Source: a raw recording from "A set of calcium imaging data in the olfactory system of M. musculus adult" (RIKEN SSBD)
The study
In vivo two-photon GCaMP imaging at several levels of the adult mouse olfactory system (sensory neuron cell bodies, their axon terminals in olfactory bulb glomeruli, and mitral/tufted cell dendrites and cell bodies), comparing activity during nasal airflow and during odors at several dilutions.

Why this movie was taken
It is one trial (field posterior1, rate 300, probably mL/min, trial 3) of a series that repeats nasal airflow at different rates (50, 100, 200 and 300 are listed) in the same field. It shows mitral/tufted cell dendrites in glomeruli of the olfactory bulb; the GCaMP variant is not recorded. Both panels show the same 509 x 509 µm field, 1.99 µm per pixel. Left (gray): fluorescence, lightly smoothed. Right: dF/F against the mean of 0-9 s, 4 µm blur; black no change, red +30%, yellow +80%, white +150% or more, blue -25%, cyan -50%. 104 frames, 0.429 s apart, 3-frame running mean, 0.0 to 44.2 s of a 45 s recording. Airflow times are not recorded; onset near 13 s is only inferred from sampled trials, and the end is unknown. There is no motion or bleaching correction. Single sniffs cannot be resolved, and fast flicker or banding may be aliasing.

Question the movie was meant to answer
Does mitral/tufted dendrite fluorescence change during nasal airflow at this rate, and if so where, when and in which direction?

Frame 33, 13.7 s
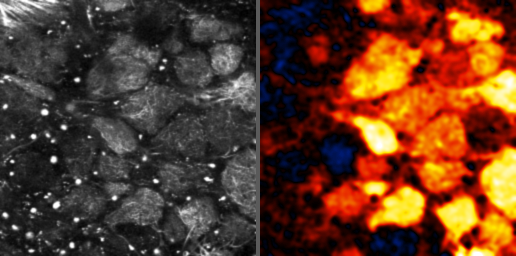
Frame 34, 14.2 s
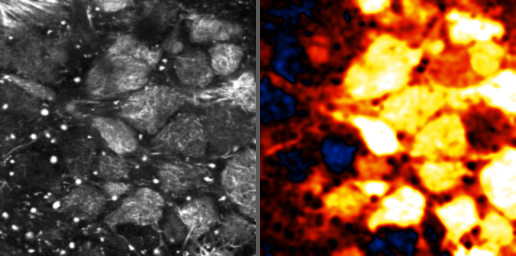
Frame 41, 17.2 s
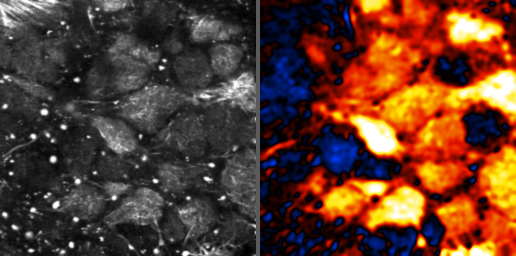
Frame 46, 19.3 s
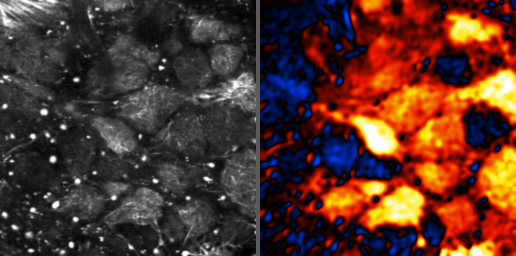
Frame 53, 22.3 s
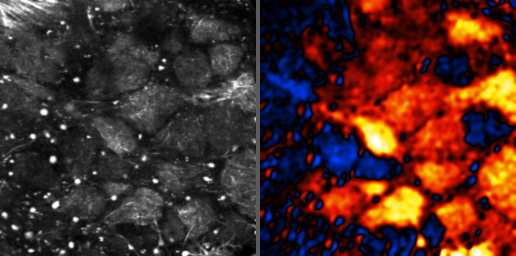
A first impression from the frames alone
Glomerulus held low for about 11 s, then reverses into a slow after-rise that outlasts the trial. Seen: calcium falls by 13.7 s, settles near -17 to -20%, recovers at about 25.3 s, crosses zero near 27 s, reaches about +28% and is still about +16% at 44.2 s. The after-rise lasts longer than the drive and is larger than any of this glomerulus's pre-airflow swings. The depth hardly changes while the excited neighbour decays, so inhibition scaled to that neighbour is a poor fit. Established: loss of receptor-neuron input, lateral inhibition and rebound are all known in the bulb. Inference: airflow may silence a tonically active receptor population that fires above rest for tens of seconds afterwards. The notes say the low and offset rise recur in two other trials at this rate. The mechanism and the end of the after-rise are unknown.

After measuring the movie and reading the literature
Silenced olfactory glomerulus overshoots after airflow stops
While air flows through the mouse's nose, one unit of the smell centre drops below its resting activity, and when the air apparently stops it climbs above rest and stays there for at least 16 seconds, in 3 of 3 trials at the fastest flow and progressively more weakly at slower flows.

What is missing comes first. There are no blank trials, airflow or breathing records, receptor or glutamate imaging, or inhibitor tests, so cause and mechanism are untested. The data are one field of one animal.

The observation is real. A glomerulus left of the elongated central one darkens when airflow apparently starts, stays dark about ten seconds, then brightens above rest until recording ends. In the main movie fluorescence is -24% at 16-24 s, crosses zero at 27 s, and is +31% at 28-39 s and +24% at 42-45 s. Five-second baseline averages stay within -6 to +3%. Both phases occur in 3 of 3 rate-300 trials, and weaken in single trials at 200 (-12/+24%), 100 (-9/+10%) and 50 (-4/+3%).

Processing is unlikely to have produced it. The movie is one plane; a three-frame mean blurs only 0.4 s. Registration barely changes values and drift is alike at all rates. Signal is stronger at the core than the rim and equal on the halves facing and away from the bright neighbour; plausible dark offsets change size but not sign. Puncta dim 5% in the main trial only.

The glomerulus is not unique, and rebound is not the whole story. Of 20 hand-placed regions, 6 are low in all three rate-300 trials and 5 of those later stay elevated; several adjoin, so the independent number is smaller. But 4 of the 14 other regions also rise at 29-39 s, and one low region ends below baseline. Two regions break the rate grading: one low barely changes with rate, and one late rise is larger at rate 50. Resumed breathing or residual odour could therefore contribute.

The elongated neighbour does not set the low: it is about +200% at rates 100 to 300 while the low changes almost threefold. Pooled inhibition from rate-dependent glomeruli remains viable (r=-0.85 with the field, six trials), although rates 200 and 300 share a field mean and differ twofold in the low. Loss of tonic excitation is equally viable: mitral/tufted suppression nearly always accompanies less glutamate in odour work (PMC8059884). Whether receptor neurons fire above rest afterwards, as the first reader proposed, cannot be seen here.

The nearest paper opened, PMC3578271, reports odour-inhibited juxtaglomerular neurons rebounding above rest in 4 of 7. What may remain new is a long after-rise in mitral/tufted dendrites after plain airflow. Ten searches of open papers are a thin test, and the likely source paper, Iwata et al. 2017 (an inference), could not be opened. Verdict: observation confirmed, mechanism only partly supported, a new case of a known kind.

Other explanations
1) Pooled inhibition then disinhibition, about 40%. For: the low tracks the field mean over six trials (r=-0.85, p=0.03). Against: field mean at 200 (+0.40) equals that at 300 (+0.40 to +0.44) but the low is half as deep; n=6 at four rates, with rate as a common cause. 2) Elongated neighbour alone, about 5%: it is +201 to +207% at 300, +225% at 200, +201% at 100, +155% at 50 while the low is -24 to -27, -12, -9, -4%. 3) Motion, focus, bleaching, about 3%: shift is rate-independent; puncta at most -5%, one trial. 4) Light spill, about 3%: core stronger than rim, both halves alike, and the neighbour is -3 to +2% at 40-45 s when G1 is +16 to +24% at 200-300. Against me: detrending was not done, and raw late-window traces of the two correlate at 0.67 and 0.63 in two of three rate-300 trials, 0.23 in the third, as two decaying signals would. 5) Spontaneous slow bursts, about 5% as a full account: rat mitral bursts exceed 100 s (PMC4254087), but three trials are time-locked; may explain the variable decay. 6) Haemodynamic dimming, about 4%: not directly excluded. 7) Resumed breathing or residual odour after offset, about 15% contribution to the late rise; it would also explain rises in regions never suppressed; untestable here.

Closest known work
Nearest: PMC3578271 (opened): juxtaglomerular neurons inhibited by odour; 4 of 7 rebounded above prestimulus firing after odour ended. Same: inhibition then overshoot at offset. Differs: juxtaglomerular cells, odour, rapid resumption, no flow series. Left as new: mitral/tufted glomerular dendrites, plain airflow, rate series, elevation outlasting a roughly 10 s stimulus. PMC8059884 (opened): suppressed mitral/tufted calcium nearly always accompanies suppressed glutamate; odours, no lasting after-rise in passages read. PMC11908152 (preprint, opened): suppression in mitral/tufted glomeruli grows with odour concentration; odour only. PMC8691435 (opened): bee glomeruli inhibited by clean airflow, inhibition not significantly graded by flow. PMC13116878 (opened): basal glomerular activity depends partly on receptor spiking. PMC3027679 (opened): rat nasal flow rate and mitral activity; no offset rise in passages read. PMC7335155 (opened): inhibitory responses in receptor-terminal glomeruli. PMC4254087 (opened): long spontaneous mitral bursts.

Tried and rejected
Rejected as full explanations: motion and focus; spill (rim/core and split-half tests); the elongated neighbour alone; ordinary baseline swings; dark-offset error. Rejected claim: that this glomerulus is unique (5 of 6 low regions behave similarly). Rejected claim: that suppression alone accounts for the after-rise (4 of 14 regions not low by the test also rise, 1 of 6 low regions fails). Low predicts after-rise across six trials (r=-0.91, p=0.011) and suppressed tiles (Spearman -0.39, n=48, tiles not independent), but both follow rate. Exponential fits: output truncated, not used. Projection and averaging: single-plane movie, no projection or excerpting; the 3-frame running mean blurs timing by about 0.4 s and cannot make an 11 s low or 16 s rise. Baseline division by 0-9 s cannot by itself make them, since 9-13 s stays near zero in the main trial.

